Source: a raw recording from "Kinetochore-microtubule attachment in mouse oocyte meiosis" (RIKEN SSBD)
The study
The authors ask how the stability of kinetochore-microtubule attachments is regulated in space and time during meiosis I in mouse oocytes, including the parts played by kinases and by the phosphatase PP2A.

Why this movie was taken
It is one of a set of recordings of oocytes each expressing one PP2A regulatory subunit (B56, B55 or PR72) fused to three mEGFPs, apparently made to compare where the subunits are found. This oocyte expresses 3mEGFP-B56; no drug or other treatment is stated. Left panel: confocal fluorescence, green for the B56 fusion and magenta for H2B-mCherry (chromosomes), a maximum projection of 17 planes 1.5 µm apart, so depth is lost. Right panel: transmitted light, middle plane only. 66 frames, about 15 min apart, 0 to 976 min; the meiotic stage at time 0 is not recorded. The field is 30 µm wide (0.068 µm per pixel). Images are smoothed, gamma 0.8, with one fixed contrast per channel for this movie, so a weak channel may show mostly background; bleaching is uncorrected. One frame is missing and black. Jumps of the whole field are probably the microscope re-centring. The recording was not chosen for what it shows.

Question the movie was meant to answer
Where is the B56 fusion relative to the chromosomes, and does its distribution or intensity change over the recording?

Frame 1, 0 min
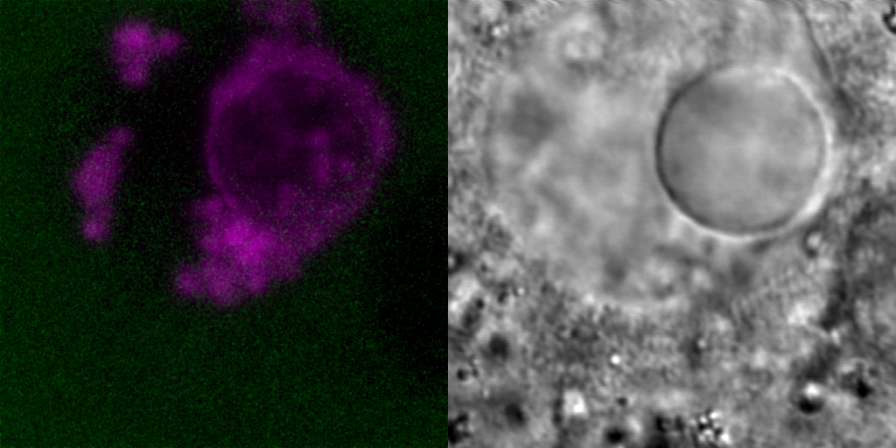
This is a fully grown mouse oocyte in prophase I, its germinal vesicle (nucleus) intact; one frame cannot show whether it is still arrested or already resuming meiosis. Transmitted light shows the nucleus as a smooth area within granular cytoplasm, holding one large nucleolus about 12 µm across. H2B-mCherry marks chromatin wrapped around that nucleolus, with a brighter mass beside it and separate clumps farther out, probably against the nuclear envelope. This resembles the "surrounded nucleolus" state, which in other work goes with transcriptional silencing and competence to mature.

When meiosis resumes, Cdk1 activation normally breaks down the envelope, chromatin condenses into 20 bivalents, and a spindle assembles without centrioles. Kinetochores then attach to microtubules over several hours before homologues separate and a polar body forms. Aurora kinases destabilise attachments by phosphorylating kinetochore proteins. PP2A opposes them, and its B56 subunit, which binds BubR1 in other studies, can bring it to kinetochores. The recording asks where B56 sits as this unfolds.

For now, 3mEGFP-B56 is faint and diffuse in the cytoplasm and strongly excluded from the nucleus: the nucleoplasm carries only about a sixth of the cytoplasmic signal and the nucleolus almost none. The fusion is therefore probably kept away from the chromosomes by the intact envelope. It forms no foci on chromatin, as expected before kinetochores mature, although so weak a signal could hide a small bound pool.

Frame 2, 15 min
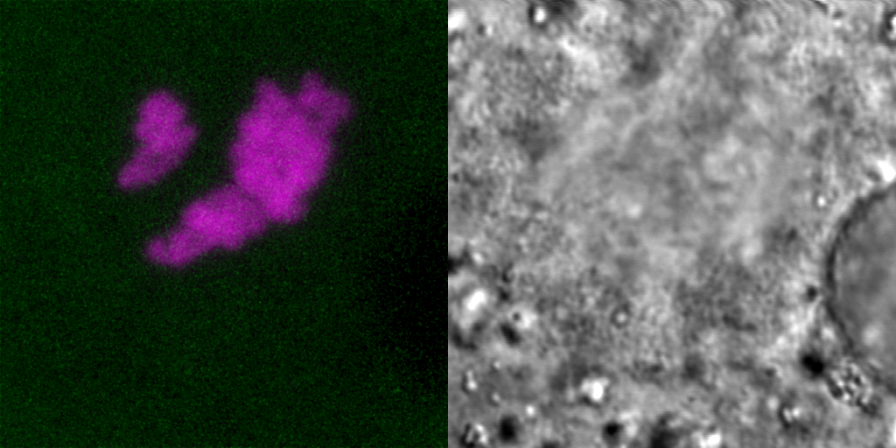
The oocyte has undergone germinal vesicle breakdown, the first visible step of resumed meiosis. Transmitted light no longer shows a nuclear boundary or nucleolus, only a fine-grained zone within the coarser cytoplasm. Losing both within 15 min means Cdk1 was probably already rising at 0 min.

Chromatin that had wrapped the nucleolus has collapsed inward into a brighter, lobed mass, with one clump still apart. The stronger H2B-mCherry fits condensation and packing, though the individual bivalents are not resolved. Nucleolar dispersal probably removed the core that kept this chromatin spread as a shell.

3mEGFP-B56 now fills the former nuclear space at about the cytoplasmic level, a rise of several-fold there, as expected once the envelope stops excluding it. PP2A-B56 thus probably gains access to the chromosomes, but no kinetochore-like foci are visible yet.

The large smooth sphere at the edge of the field excludes B56. It already lay beside the nucleus at 0 min, so it is not the nucleolus but probably an oil droplet from microinjection.

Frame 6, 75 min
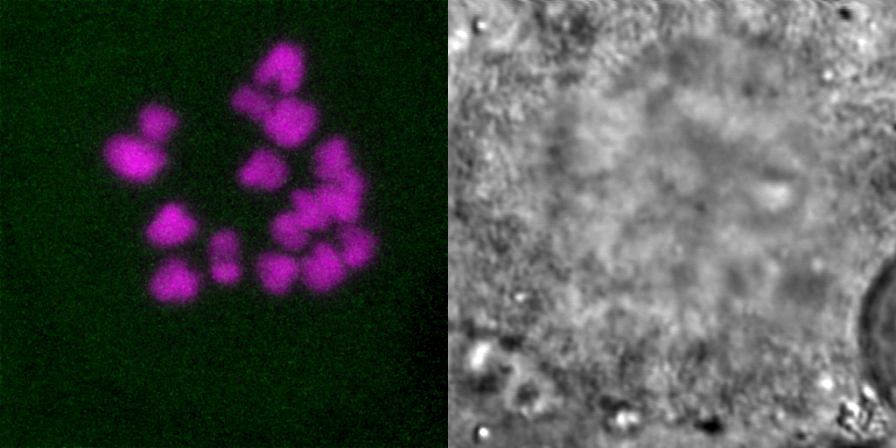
The condensed chromatin mass has resolved into individual bivalents, marking early prometaphase. H2B-mCherry shows a still-compact mass at 30 min, the first clefts at 45 min, and mostly separate bodies by 60 to 75 min. I count roughly 16, so with some overlapping in projection this fits the expected 20. Condensin-driven compaction probably does much of this, each bivalent shortening while chiasmata keep its homologues joined. The horseshoe and dumbbell outlines fit such joined pairs.

The bivalents also move apart, spreading around a largely chromosome-free centre. In other mouse oocytes, microtubules nucleated from many organising centres form a ball that pushes chromosomes to its surface. The smooth, granule-poor zone in transmitted light could house such a ball, but tubulin is unlabelled, and some of the open centre existed at 15 min.

3mEGFP-B56 stays faint and diffuse, without foci on the now-separate bivalents. Any kinetochore pool is still below detection, so lack of chromosome resolution was not what hid it earlier.

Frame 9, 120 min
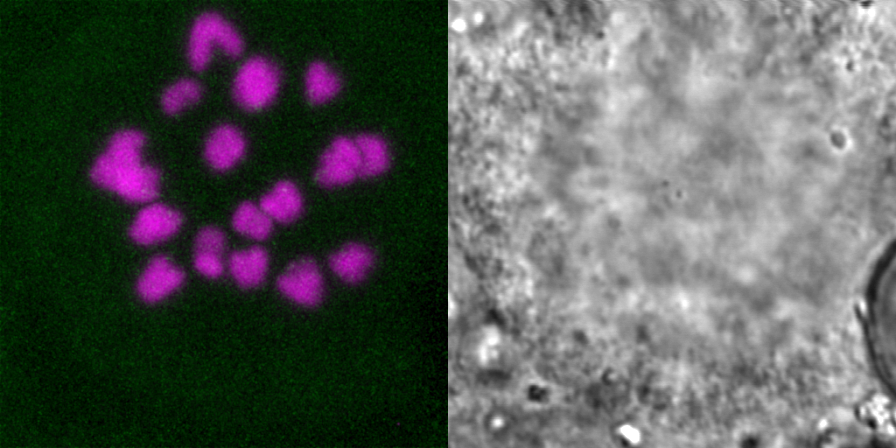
The bivalents continue to disperse through early prometaphase, with no belt or metaphase plate yet. The crowded group on one side opens into separate bodies by 105 min, and one bivalent travels roughly 5 µm away from its neighbours, fastest between 90 and 105 min. Spreading then slows. The whole set widens only from about 18 to 20 µm, so this is mostly rearrangement within the existing territory. Some bivalents draw closer instead, such as those at the opposite edge, and one remains centrally in projection, so outward pushing alone does not explain the pattern. Growing microtubules, chromosome-arm motors and early lateral kinetochore contacts probably all contribute. Homologues remain joined, as the persistent V-shaped and dumbbell outlines suggest.

3mEGFP-B56 remains largely diffuse but begins to gather on the chromosomes. Faint specks appear on several bivalents at 105 min and on more at 120 min, while the surrounding cytoplasm shows almost none. This is probably early kinetochore recruitment, although each speck is only slightly brighter than noise and none has yet been followed from frame to frame.

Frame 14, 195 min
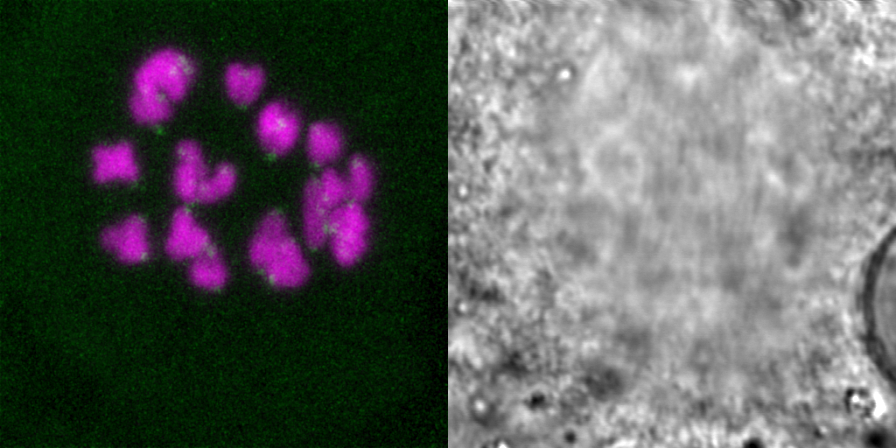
PP2A-B56 is now accumulating at probable kinetochores. From 150 min, small 3mEGFP-B56 foci recur at bivalent edges and tips, and by 195 min most bivalents carry them while the diffuse pool stays low. One bivalent keeps its focus at the same end from 165 to 180 min, so these are not noise. Mouse centromeres are near-terminal, so tip foci fit kinetochores, although no kinetochore marker confirms this. In mitotic cells BubR1 recruits PP2A-B56 to the outer kinetochore and shugoshin to the centromere (PMC7072534); either could act here, letting PP2A oppose Aurora kinases as attachments form.

The bivalents meanwhile form a ring with an almost empty centre by 165 to 180 min, and several foci face inward, toward the presumed microtubule mass. This resembles the prometaphase belt known in mouse oocytes, or a ball's rim in projection. By 195 min the set shortens from about 20 to 16 µm along one axis and bivalents again overlie the centre. Faint parallel striations along that axis may be spindle fibres, suggesting the ball is becoming bipolar.

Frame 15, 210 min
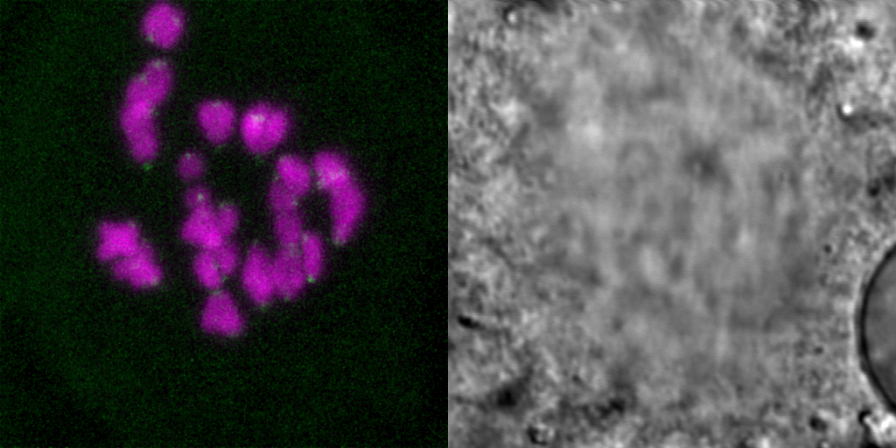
The oocyte's presumed spindle is probably elongating and drawing the bivalents out along its axis. The H2B-mCherry-marked set lengthens from about 16 to at least 22 µm parallel to the striations, while its width stays near 18 to 19 µm. One bivalent now lies far out, probably toward a pole, and the ring gives way to loose files. The earlier shortening was therefore transient, not the start of congression.

Several bivalents now look stretched along this axis. One slender bivalent carries 3mEGFP-B56 foci at both ends, as expected if its homologues' kinetochores face opposite poles, although attachment and tension are not measured. Lateral sliding along microtubules or reorientation of the whole set could also produce this spread, and overlap in projection could make neighbours look like one stretched bivalent.

B56 foci stay small and of similar brightness, including on the outlying bivalent. PP2A-B56 thus remains at probable kinetochores before alignment, when attachments are probably still being corrected.

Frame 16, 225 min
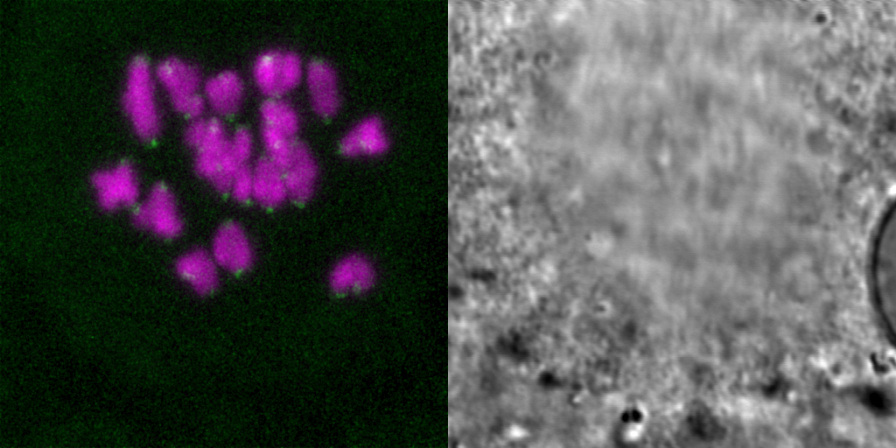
The bivalents are probably moving from loose files toward paired, tension-bearing attachments. Several now lie parallel with their long axes along the presumed spindle axis, and 3mEGFP-B56 foci sit at their ends, some just beyond the H2B-mCherry edge. That is where poleward-pulled kinetochores would be. Four foci on neighbouring central bivalents face the same way in a rough row, which suggests a shared pole direction, though spindle microtubules are unlabelled and tension is unmeasured. One bivalent keeps its tip focus from 210 min, so this pool is stable over 15 min.

Alignment is incomplete: at least six bivalents lie outside the main group. One isolated bivalent has two foci on the same side, possibly both kinetochores facing one pole, and may have moved into the imaged depth.

The set now spans about 16 µm axially, but the field shifted about 3 µm, so the outlier seen at 210 min may have left view; neither compaction nor continued spindle elongation is established. PP2A-B56 is thus still present on probable kinetochores while attachments are being sorted.

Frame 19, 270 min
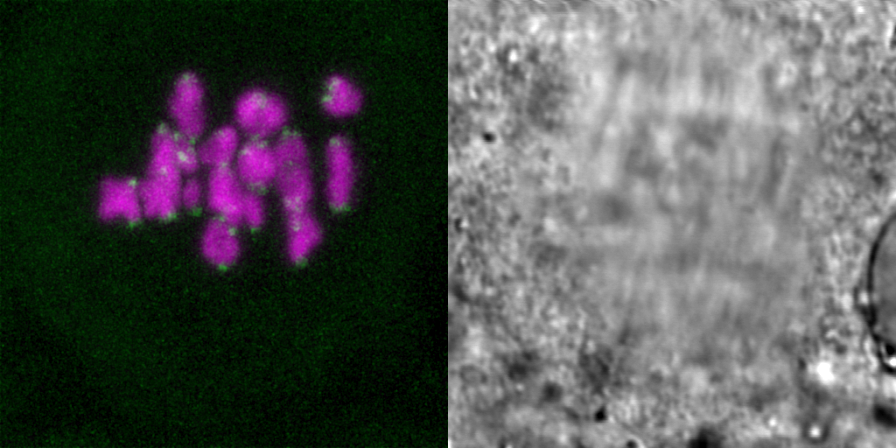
The oocyte is probably moving into late prometaphase, with more bivalents gathering and becoming bi-oriented, though it has no tight metaphase plate yet. The H2B-mCherry-marked set spans about 22 µm axially at 240 to 255 min because two bivalents lie far toward one pole. By 270 min that gap is empty and the visible set spans about 13 µm. One of the two may have rejoined at the group's edge, as fast congression would allow, but leaving the imaged depth cannot be excluded. A bivalent now lies apart on the opposite side, with its foci clustered on one face; no separate body was seen there at 240 to 255 min, so it has moved out of the group or into view.

Many bivalents now lie parallel. One slender bivalent at the flank keeps 3mEGFP-B56 foci at both ends from 240 to 270 min, which fits sustained opposing pull and strengthens the bi-orientation reading. Some ends show two foci, possibly sister kinetochores.

Clearer striations on both sides of the group suggest a better-organised bipolar spindle. B56 on the chromosomes nearly doubles between 225 and 270 min while the diffuse pool does not rise, so recruitment continues as bivalents align. PP2A-B56 could thus help stabilise the attachments.

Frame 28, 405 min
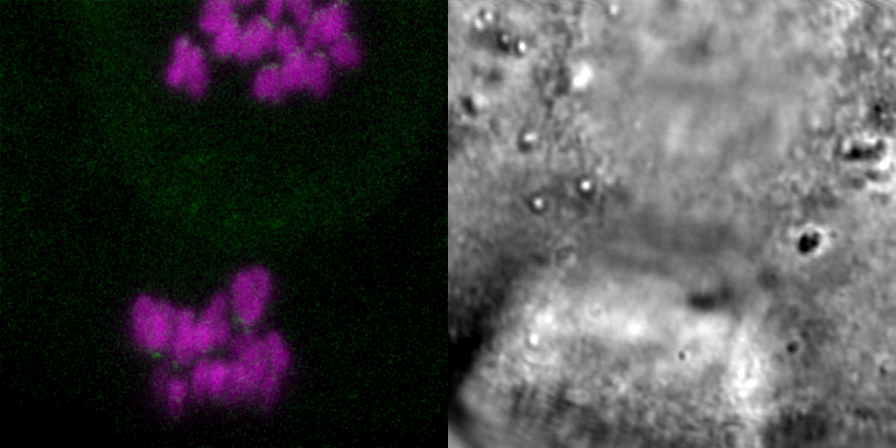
The oocyte has entered anaphase I, separating its homologues abruptly after a long period of alignment. From 300 to 390 min the bivalents stay mostly parallel, with 3mEGFP-B56 at many outward-facing ends, and the bivalent that lay apart probably rejoins the group. Their axial spread falls from about 14 to 10 µm by 360 min but is near 12 µm at 390, so alignment never becomes tight.

By 405 min two chromosome groups sit roughly 20 µm apart. APC/C activation probably let separase cleave arm cohesin, freeing the homologues; V-shaped bodies fit sister pairs still joined at centromeres. One group lies in a smooth bulge at the cortex, probably the forming polar body, so the spindle had probably reached the cortex.

B56 on the chromosomes keeps rising until about 360 min. Its foci dim by roughly a fifth by 390 min, then by about half again at 405. Those that remain sit mostly on the pole-facing ends of the separated chromosomes, where kinetochores lead, and are clearest in the group staying in the oocyte. PP2A-B56 may be leaving kinetochores as Cdk1 and BubR1 signalling falls; depth and bleaching could contribute. A centromeric pool that protects sister cohesion may be part of what remains.

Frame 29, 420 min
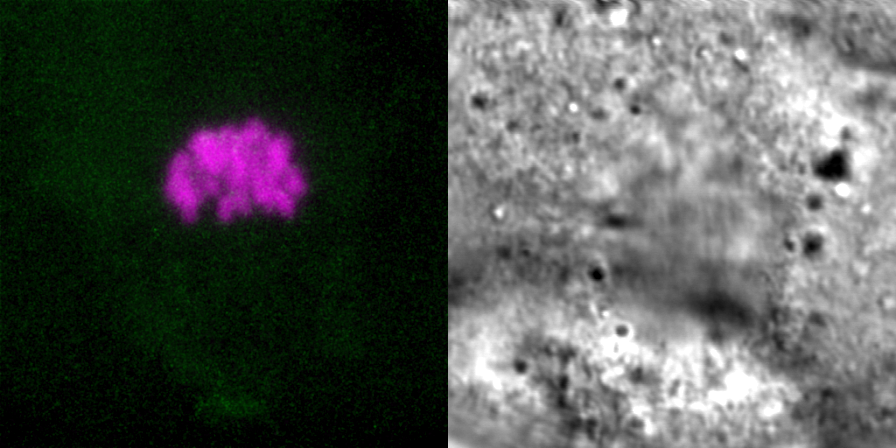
The oocyte is probably in late anaphase to telophase I, packing one separated set of chromosomes into a dense cluster. This is most likely the set retained in the oocyte, because the field seems to have shifted and its partner, near the cortical bulge, now lies outside the view or imaged depth. The cluster narrows from about 13 to 10 µm and its H2B-mCherry brightens, as expected when chromosomes converge on a spindle pole, though a change in depth could add to this.

Chromosome arms trail toward the bulge, which fits kinetochores leading poleward. Fine parallel striations between the cluster and the bulge are probably midzone microtubules.

3mEGFP-B56 is much reduced but not gone: a short row of faint foci lies along the cluster's pole-facing side, away from the bulge, where leading kinetochores and centromeres should be. The steep fall within 15 min, with the diffuse pool persisting, favours release over bleaching, although crowding or depth could hide weaker foci. A faint, broad B56 patch also appears toward the bulge, on the side where the partner set should lie. It could be a midzone pool or cortical signal.

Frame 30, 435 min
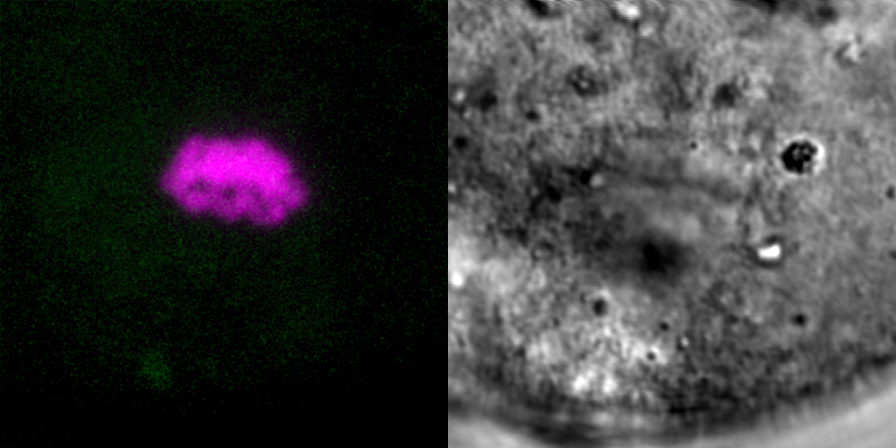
The retained chromosome set is probably completing telophase I, compacting into a flatter plate. Its H2B-mCherry becomes brighter and more uniform, and the axial depth falls from about 7 to 6 µm while the width stays near 10 µm. The arms that trailed toward the division site have mostly drawn in, as expected when poleward movement ends and chromosomes pack side by side. In other mouse oocytes they stay condensed and proceed to meiosis II without re-forming a nucleus.

The striations beside the cluster are no longer clear, and a compact dark patch about 4 µm across replaces the broad dark band. The midzone could be narrowing toward a midbody as the cleavage furrow closes, but a changed focal plane could produce the same look. The partner set is still unseen although the cell edge is now in view, so polar body extrusion is unconfirmed.

3mEGFP-B56 has now lost its last chromosomal foci and is otherwise diffuse, even though the chromosomes are at their most tightly packed. Its patch near the cortex is smaller and more compact. A midzone pool gathering into a midbody would shrink in this way, but the patch has also shifted sideways relative to the chromosomes, so its identity stays open.

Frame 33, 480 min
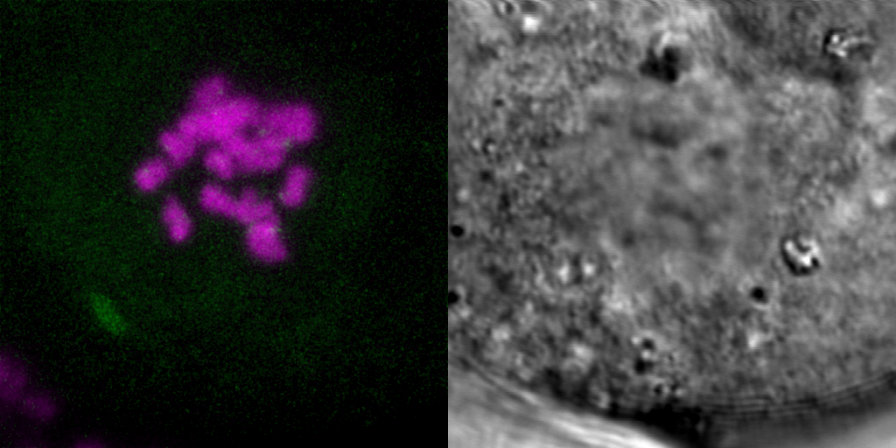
The oocyte has probably passed directly into prometaphase II, dispersing its retained chromosomes without re-forming a nucleus. The H2B-mCherry plate loosens slightly by 450 min, thickens to about 8-9 µm by 465, and by 480 spreads to roughly 13 µm with several separate rods, probably sister-chromatid pairs. They never decondense, as expected if Cdk1 activity rebounds after telophase. They lie in a granule-poor zone that could hold the new spindle, so pushing by microtubules may explain the spread.

A second H2B-mCherry set enters view at 465-480 min, beyond the oocyte's edge. It is most likely the partner set in the first polar body, supporting the extrusion left unconfirmed earlier.

Faint 3mEGFP-B56 specks now overlie some chromosomes, probably renewed recruitment to kinetochores or centromeres, though they need to persist. A discrete elongated B56 body lies between the two sets, roughly crosswise. The cortical patch was still faintly present at 450 min and unseen at 465, so the body may be that same pool, compacted. A midbody remnant is the likeliest reading: three other oocytes recorded with this fusion form a similar B56 body between their separating chromosome sets, whereas one expressing a B55 fusion does not. An aggregate of the fusion remains possible.

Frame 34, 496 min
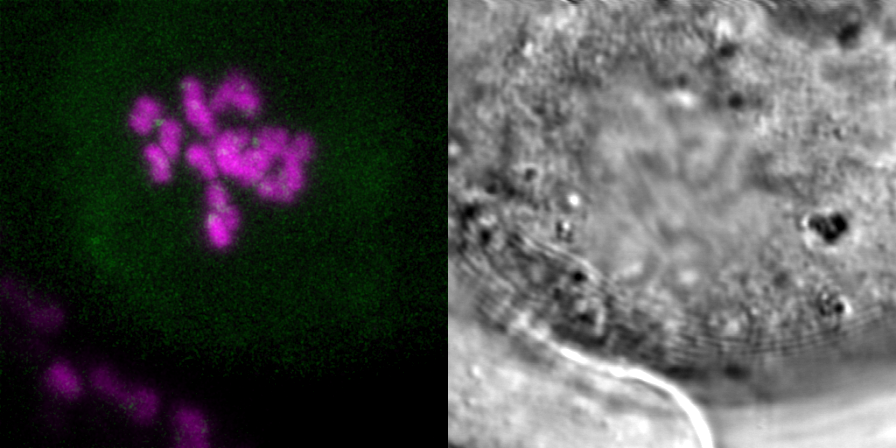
The oocyte's retained chromosomes are separating further within prometaphase II. The H2B-mCherry set still spans about 12-13 µm, but its crowded mass has opened into more distinct rods and bent bodies, so this is rearrangement inside the existing territory rather than expansion. Faint fibre-like texture in the granule-poor zone fits a spindle assembling among them, although tubulin is unlabelled and focus may have changed.

3mEGFP-B56 specks again overlie several chromosomes, now including the separate ones, and are clearly brighter than at 480 min. This recurrence strengthens the case for renewed recruitment to kinetochores or centromeres, where PP2A could regulate attachments or act on sister cohesion.

Beyond the oocyte's edge, the partner set appears as a row of separate condensed bodies that carry little or no B56, and a curved boundary now marks off a compartment at the cortex. Together these support polar body extrusion. The elongated B56 body is not in view, with at most a faint speck at the cortex. A shift of field or depth could hide it, so one frame does not show that it has dispersed.

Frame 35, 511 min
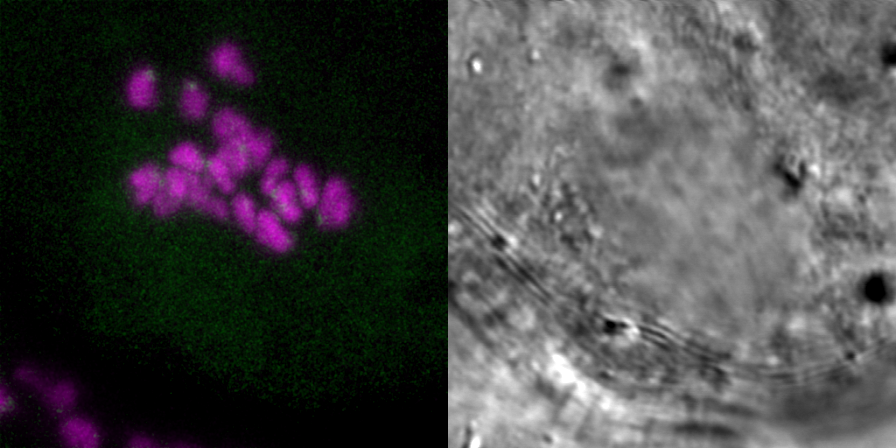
The oocyte's retained chromosomes are spreading out again in prometaphase II, probably as a spindle begins to sort them. The H2B-mCherry set widens from about 12 to 15 µm, and the crowded mass opens into some 16-18 distinguishable bodies, near the 20 sister-chromatid pairs expected. Most form a loose, irregular band, and several rods on one flank now lie nearly parallel, as microtubule capture could produce. Three chromosomes sit apart on the side away from the polar body, so congression is incomplete. The oocyte may also have turned, so part of this rearrangement could be a change of view. The granule-poor zone is smooth, without clear fibres, and spindle polarity stays unknown.

Weak 3mEGFP-B56 foci recur, now at the outward-facing ends of two of the isolated chromosomes and at a few sites in the band. These tip positions suit near-terminal centromeres and strengthen the case for renewed recruitment, still much weaker than in meiosis I; bleaching may contribute.

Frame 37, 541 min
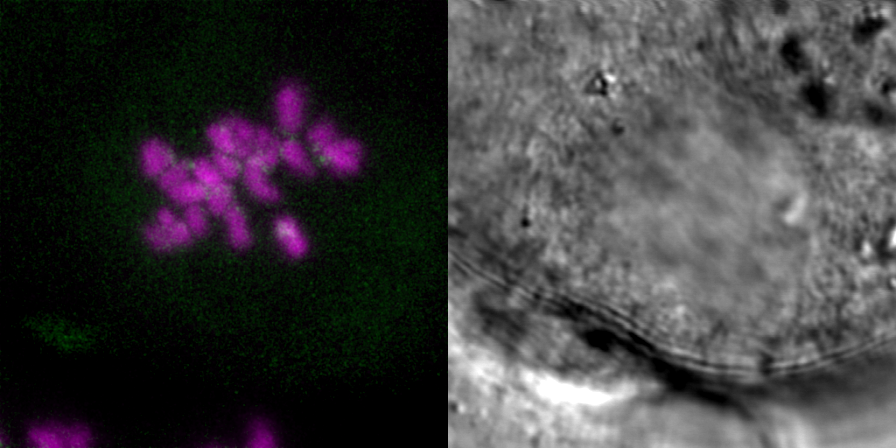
The oocyte's retained chromosomes are still being sorted in prometaphase II, exchanging places within a roughly constant territory rather than forming a plate. The H2B-mCherry set stays about 15 µm wide. At 526 min several rods lie spread along one flank, and by 541 most are drawn into an irregular, branching band, with one clearly apart on the side nearer the cortex. The three chromosomes that sat apart earlier have probably rejoined, but turning of the whole set could contribute. Faint diagonal texture in the granule-poor zone could be spindle fibres, without showing polarity.

Weak 3mEGFP-B56 foci persist, now often on inner ends or between neighbours, and the isolated chromosome carries some of the clearest signal. Recurrence across five frames makes a centromeric or kinetochore pool likely; it could act on attachments, on sister cohesion, or on both.

The elongated B56 body is in view at 526 and 541 min, just outside the oocyte's edge on the polar-body side. A midbody remnant drifting through focus fits this position, though an aggregate remains possible.

